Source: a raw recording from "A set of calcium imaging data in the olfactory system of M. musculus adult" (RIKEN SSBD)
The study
In vivo two-photon GCaMP imaging at several levels of the adult mouse olfactory system, comparing activity during nasal airflow with activity during odors at several dilutions.

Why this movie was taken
It is one trial of a series that also includes odor trials such as benzaldehyde 1:2000; here the stimulus is increased nasal airflow (rates unknown). The field is olfactory bulb glomeruli, with signal thought to come from mitral/tufted cell dendrites (inferred). The GCaMP variant is not recorded. Both panels show the same 461 x 24 µm strip, 0.66 µm per pixel. Top (gray): fluorescence. Bottom: dF/F against the mean of 36-41 s; black no change, red +30%, yellow +80%, white +150% or more, blue -25%, cyan -50%. Artificial sniffing runs at one cycle per 0.6 s (inferred). Stimulus times are not recorded; onset at about 43 s is inferred from signal timing in sampled trials of the series. Frames are 0.103 s apart, each the mean of 3 scans, covering 36.0-63.9 s of a 70 s recording. There is smoothing but no motion or bleaching correction, and detector offset is not subtracted. The trial was not selected and may be uneventful.

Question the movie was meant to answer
Does glomerular calcium signal change when nasal airflow is increased, and if so where, when and in which direction?

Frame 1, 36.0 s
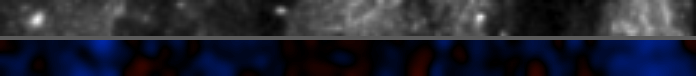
Mitral and tufted cells are probably the source of the GCaMP signal here, through the dendritic tufts they spread inside olfactory bulb glomeruli. Each glomerulus, in mouse, collects axons from sensory neurons that express one odorant receptor. Those axons release glutamate onto the tufts, calcium enters them, and GCaMP brightens, while periglomerular and short-axon cells restrain the exchange through GABA and dopamine. Many olfactory sensory neurons are also known to respond to mechanical pressure, so stronger airflow could drive or, through inhibition, suppress particular glomeruli without added odor. This trial tests that idea.

The strip crosses several textured neuropil patches, probably glomeruli, including a broad one mid-strip and a bright one near one end. Darker gaps between them may be weakly labelled periglomerular tissue or vessels, and the few compact bright spots could be juxtaglomerular cell bodies or thick dendrites.

The network is at rest, before the inferred airflow change and within the baseline window. Calcium sits near or slightly below its baseline mean, with the most uniform dip in the bright end glomerulus and only faint, scattered positive patches elsewhere. The dip could be a trough between artificial sniffs or slow spontaneous fluctuation; one frame cannot separate these from noise or slight motion.

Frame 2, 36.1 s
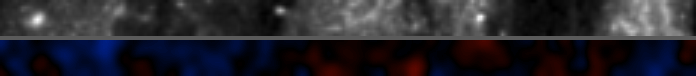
The glomerular network is still at rest, and nothing here stands out from frame-to-frame flicker. The tufts in the bright end glomerulus return most of the way to their baseline mean, leaving only a faint dip on the outer side, while the broad mid-strip glomerulus and its neighbour move slightly above baseline in patches. The glomerular tissue toward the opposite end stays slightly below it.

Losing most of the dip within 0.1 s argues against the slow spontaneous fluctuation I offered earlier for the end glomerulus. A rise this quick is possible for GCaMP if a sniff has just driven glutamate release onto the tufts, since the step is about a sixth of the inferred sniff cycle. Noise or slight tissue movement would look the same, and only a repeat near every 0.6 s would favour sniff coupling. These swings show how much the resting signal varies, so an airflow response should exceed them or last longer.

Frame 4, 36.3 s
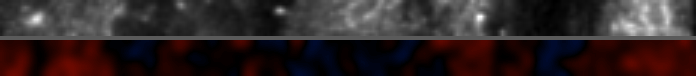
Tufts in the glomeruli at both ends of the strip probably gain a little calcium together, moving over 0.2 s from slightly below baseline to slightly above it, by well under 30%. The bright end glomerulus has now climbed steadily since 36.0 s, so its recovery looks less like the isolated flicker I took it for. The compact bright spot at the opposite end, possibly a cell body, stays near baseline while the neuropil around it rises.

The broad mid-strip glomerulus does not join in and slips back to baseline or just below, while its neighbour stays mildly positive. That mismatch argues against a uniform brightness change. Sniff-driven glutamate release with glomerulus-specific timing would fit, since a 0.3 s climb is half the inferred cycle. The texture holds its position, but slight movement in depth could still contribute. A fall over the next 0.3 s would support sniff coupling. This precedes the inferred airflow increase, so it is resting variation.

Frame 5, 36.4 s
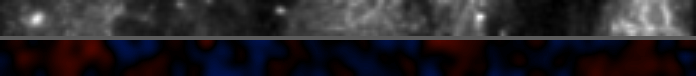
The resting network begins to give back the small rise seen at both ends of the strip, but the fall is no larger than earlier flicker. Tufts in the bright end glomerulus drop toward their baseline mean, and part of the outer side slips just below it. At the opposite end the gain shrinks to patches, strongest in the neuropil beside the compact bright spot. The broad mid-strip glomerulus stays at or slightly below baseline, while its neighbour remains mildly positive in part, as it has since 36.1 s.

A downturn here is what sniff coupling would predict, but one step is weak support. The outer margin falls furthest, yet it has risen and fallen in step with the rest of the glomerulus and the texture has not moved, so it is probably sharing the same pulse, perhaps with weaker drive, rather than showing noise or tissue movement. The slower fading of the inner part could be calcium clearance. A second rise near 36.9 s would be the better test.

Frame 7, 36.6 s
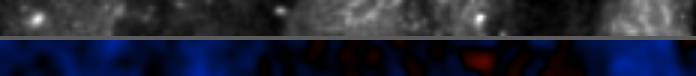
Tufts in the glomeruli at both ends of the strip probably lose calcium together, passing from slightly above to clearly below their baseline mean over 0.2 s, by less than 25%. The bright end glomerulus falls in two successive steps and dips almost throughout, as at 36.0 s. That spacing matches one inferred sniff cycle, so the rise and fall now look more like sniff-coupled glutamate drive followed by calcium clearance. It is still only one cycle.

Since the baseline mean averages many sniffs, a trough below it is expected. The broad mid-strip glomerulus stays near baseline, which argues against uniform dimming. However, the dip also spreads through weakly labelled tissue near the opposite end, which may hold dim tufts sharing the same input, though tilt or depth movement remains possible. The small positive patch at the compact bright spot beside the mid-strip glomerulus is probably a slight shift of that spot.

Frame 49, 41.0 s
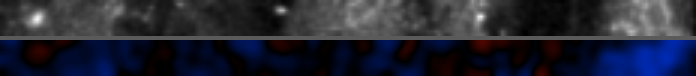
The two end glomeruli follow the artificial sniff cycle after cycle, with no sustained activation before the inferred airflow onset. From 36.6 s their tufts rise and fall together about every 0.6 s, usually by some 15% from trough to peak and varying between sniffs, with peaks up to +20% at the end opposite the bright glomerulus. In the cycle just before 41.0 s that end and its dim neighbouring neuropil go from mostly below their baseline mean to modestly above it within about 0.2 s, then fall below again by 40.8-40.9 s. The repetition supports pulsed glutamate drive and calcium clearance, although breathing or heartbeat movement could contribute. The broad mid-strip glomerulus again changes little, so coupling differs between glomeruli.

The bright end glomerulus departs from this briefly. It pulsed to about +8 to +11% as late as 39.9 s, but in the cycle from 40.2 s it stays below its mean and dips to about -15% at 40.9 s. A weaker sniff input or more local inhibition could do this. The opposite end still rises, so uniform bleaching cannot explain it, and one weak cycle does not show a lowered resting level.

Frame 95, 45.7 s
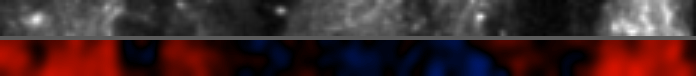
The glomeruli at both ends of the strip are now strongly driven, as expected if the inferred airflow increase has excited their sensory neurons. After more weak resting pulses, calcium in the bright end glomerulus jumps at 43.9-44.0 s, reaching about +70% by 44.2 s. The opposite end starts about 0.1 s later and builds over successive sniffs, from about +40% at 44.2 s to about +50% at 44.8 and 45.4 s. In the latest cycle both peak near +50%, the bright one at 45.3 s, and fall to about +20% by 45.7 s. Glutamate pulses probably arrive before calcium and GCaMP recover, so pulses ride on a raised floor that is already sinking in the bright glomerulus.

The lag and the flat mid-strip glomerulus argue against movement or uniform brightening. Dim neuropil beyond the gap near the opposite end also rises, to about +27%, but the compact spot there hardly changes, so it is probably not a strongly recruited cell body. The mid-strip glomerulus's neighbour ends slightly below baseline, perhaps through lateral inhibition, though the dip is close to resting flicker.

Mechanical stimulation could explain this selectivity, but so could trace odor in the airstream.

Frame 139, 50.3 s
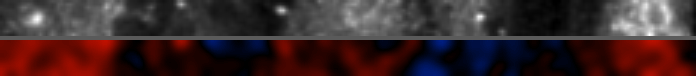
The raised floor of the airflow response has gone, while sniff-coupled pulses persist in both end glomeruli. In the bright glomerulus the troughs sink from about +20% at 45.7 s to about +5% by 46.9 s and reach baseline by 49.3-49.8 s. Peaks fall from about +36% at 46 s in both ends to only about +17 to +21% near 50.2 s, yet each pulse still spans nearly 20% from trough to peak. The sustained part therefore fades faster than the pulsing part. Sensory neuron adaptation or presynaptic inhibition of their axon terminals by GABA and dopamine could cause this, but the airflow may simply have been reduced, as its offset is unrecorded.

The tufts climb from trough to peak within about 0.3 s and return to baseline as quickly, so slow clearance alone is a less likely cause of the earlier raised floor; input was probably stronger or longer then. The earlier lag between the two ends is not evident at this peak.

The dim neuropil beyond the gap loses most of its rise too. The broad mid-strip glomerulus turns only faintly positive just after the peak, while its neighbour stays slightly below baseline, which is close to resting flicker but would fit weak inhibition or slow drift.

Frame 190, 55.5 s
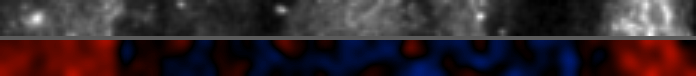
Sniff-coupled calcium pulses persist in both end glomeruli without any sustained elevation, and their peaks are drawing close to resting size. In the latest cycle tufts dip below baseline in the trough near 55.2-55.3 s, then climb to only about +13 to +14% by 55.5 s. Until about 53.5 s troughs mostly stayed near baseline, but from about 54 s both ends repeatedly dip 5-9% below it, so clearance now outlasts each input pulse. Resting peaks before the inferred onset were often about +8 to +11%, so drive is only a little stronger than then. Either adaptation or a return to lower airflow would fit.

The bright glomerulus slips below baseline by 55.1-55.2 s, while the opposite one is still positive at 55.1 s, though both rise together. Briefer glutamate release or faster inhibition could end its pulse sooner, and this mismatch argues against shared movement.

The broad mid-strip glomerulus rises alone to about +11% near 53.4 s, just as the end glomeruli fall, then returns to or slightly below baseline within about 0.2 s. That isolated pulse may be spontaneous input. Its neighbour stays within a few percent of baseline.

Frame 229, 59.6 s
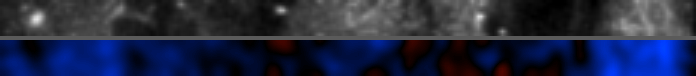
Both end glomeruli have gone from pulsing above baseline to staying below it, so their sniff-coupled drive has dropped sharply. The last pulse to rise above baseline is at 56.1 s. The bright glomerulus then fails to recover on the next sniff and sinks from baseline at 56.3 s to about -22% by 57.1 s. It stays roughly 15-23% down thereafter, and its pulses shrink to about a third of their former size. The opposite glomerulus recovers almost to baseline on some sniffs, as near 59.1 s, and otherwise dips to about -15%. Dim neuropil near that end also settles several percent lower.

A step completed in under a second points to a change of input, such as reduced airflow reaching adapted sensory neurons or lasting presynaptic inhibition, rather than slow bleaching. The broad mid-strip glomerulus stays within a few percent of baseline, which also argues against uniform dimming, though an abrupt focal shift at the ends remains possible.

The mid-strip glomerulus's neighbour rises from 58.3 s to about +14% at 58.6 s, then fades by about 59.3 s, near the deepest loss in the end glomeruli. Relief from lateral inhibition is possible, as is a spontaneous event.

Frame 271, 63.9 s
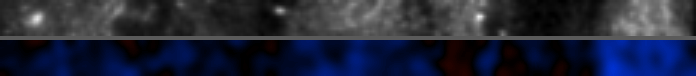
Weak sniff coupling survives in both end glomeruli, but on a lowered calcium floor. Pulses continue about every 0.6 s at about 8-11% from trough to peak, including a stronger sniff at 62.8 s that briefly lifts the end opposite the bright glomerulus to about +8%. In the latest cycle the tufts sink together to a trough near 63.7 s, then partly recover by 63.9 s. The bright glomerulus stays below baseline throughout: its deepest troughs, near -24%, come at 60.1-60.6 s, and it now moves between about -10 and -20%. The opposite one goes from about -4% to about -15% and back. Input therefore seems reduced rather than lost.

The broad mid-strip glomerulus is now also about 5% below baseline, so slow bleaching or drift could add a few percent everywhere. The deeper loss in the bright glomerulus still suggests local adaptation, inhibition or focal drift. The mid-strip glomerulus's neighbour shows only flickering positive patches.

Overall, the inferred airflow increase was followed by a selective, transient calcium rise in the end glomeruli, strongest at 44.2 s in the bright one and at 44.8-45.4 s in the other. This trial cannot separate mechanical drive from trace odor, or prove that the later fall is suppression.

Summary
Sensory axons probably drive mitral and tufted tufts with glutamate on each sniff, while local GABA and dopamine may limit that drive. From 36 to 44 s both end glomeruli pulsed weakly, about 15% from trough to peak every 0.6 s. A deeper dip in the bright one near 41 s was brief.

At about 44.0 s calcium in the bright glomerulus jumped within two or three frames, averaging about +70% at 44.2 s and up to +80% in parts. The opposite end followed about 0.1 s later and peaked near +50% at 44.8-45.4 s. Dim neuropil near that end rose to about +27%, while the broad mid-strip glomerulus stayed flat. The raised floor was mostly gone in about 3 s and peaks fell to about +20% by 50 s, but sniff pulses continued. After 56.1 s the bright glomerulus stopped rising above baseline and sank to about -22% by 57.1 s. It was lowest around 57-61 s, then partly recovered by 63.9 s. That step argues against slow drift or bleaching as the main cause, and probably marks the end of stronger airflow.

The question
The movie answers partly. Calcium rose selectively in the two end glomeruli and the dim neuropil near one of them, from about 44.0 s. The mid-strip glomerulus changed little, although in the benzaldehyde trial of the same field it rises to more than +100%, so it can report activation. In that odor trial the opposite end is suppressed by about 24%, whereas airflow excites it. The two stimuli therefore recruit different glomeruli, and carry-over of benzaldehyde is an unlikely cause here.

The direction later reversed, from about 56.3 s in the bright glomerulus, which remained below baseline at 63.9 s. The fall at the opposite end was weaker and intermittent. The odor responses also change at about 56 s, which supports a shared stimulus end. Stimulus times remain unrecorded, so linking these changes to airflow is inference. One trial cannot exclude other trace odors, and percentages are approximate because detector offset remains.

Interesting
1. The bright glomerulus drops abruptly about 12 s after its onset and stays low for at least 7 s. This could be an offset response: weaker sniff drive reaching adapted sensory neurons, or lasting presynaptic inhibition. It also ends below baseline after benzaldehyde, but gradually, so the undershoot may not be special to airflow. The step is clear, its cause uncertain; sideways movement is under 0.5 µm, but a depth shift is possible. Vary airflow duration, block GABA-B and D2 receptors, and image a calcium-independent marker.

2. Its sustained response fades within a few seconds while pulses of nearly 20% persist, so the glomerulus may discount steady airflow yet keep sniff timing. I am fairly confident of the pattern, not the site. Image sensory axons and tufts together during constant airflow.

3. The end glomeruli, which pulse most clearly at rest, also respond most strongly to airflow, so resting sniff coupling may predict airflow sensitivity. It does not predict odor sensitivity, since the weakly pulsing mid-strip glomerulus responds strongly to benzaldehyde. In other work airflow-evoked responses in sensory axons occur in about half of glomeruli, with differing amplitudes (PMC13116878). Confidence is low with so few glomeruli here. Map coupling, airflow and odor responses across many glomeruli, using filtered air to address trace odor, and mice lacking CNGA2, in which sensory neurons lose mechanosensitivity (PMC12506969).

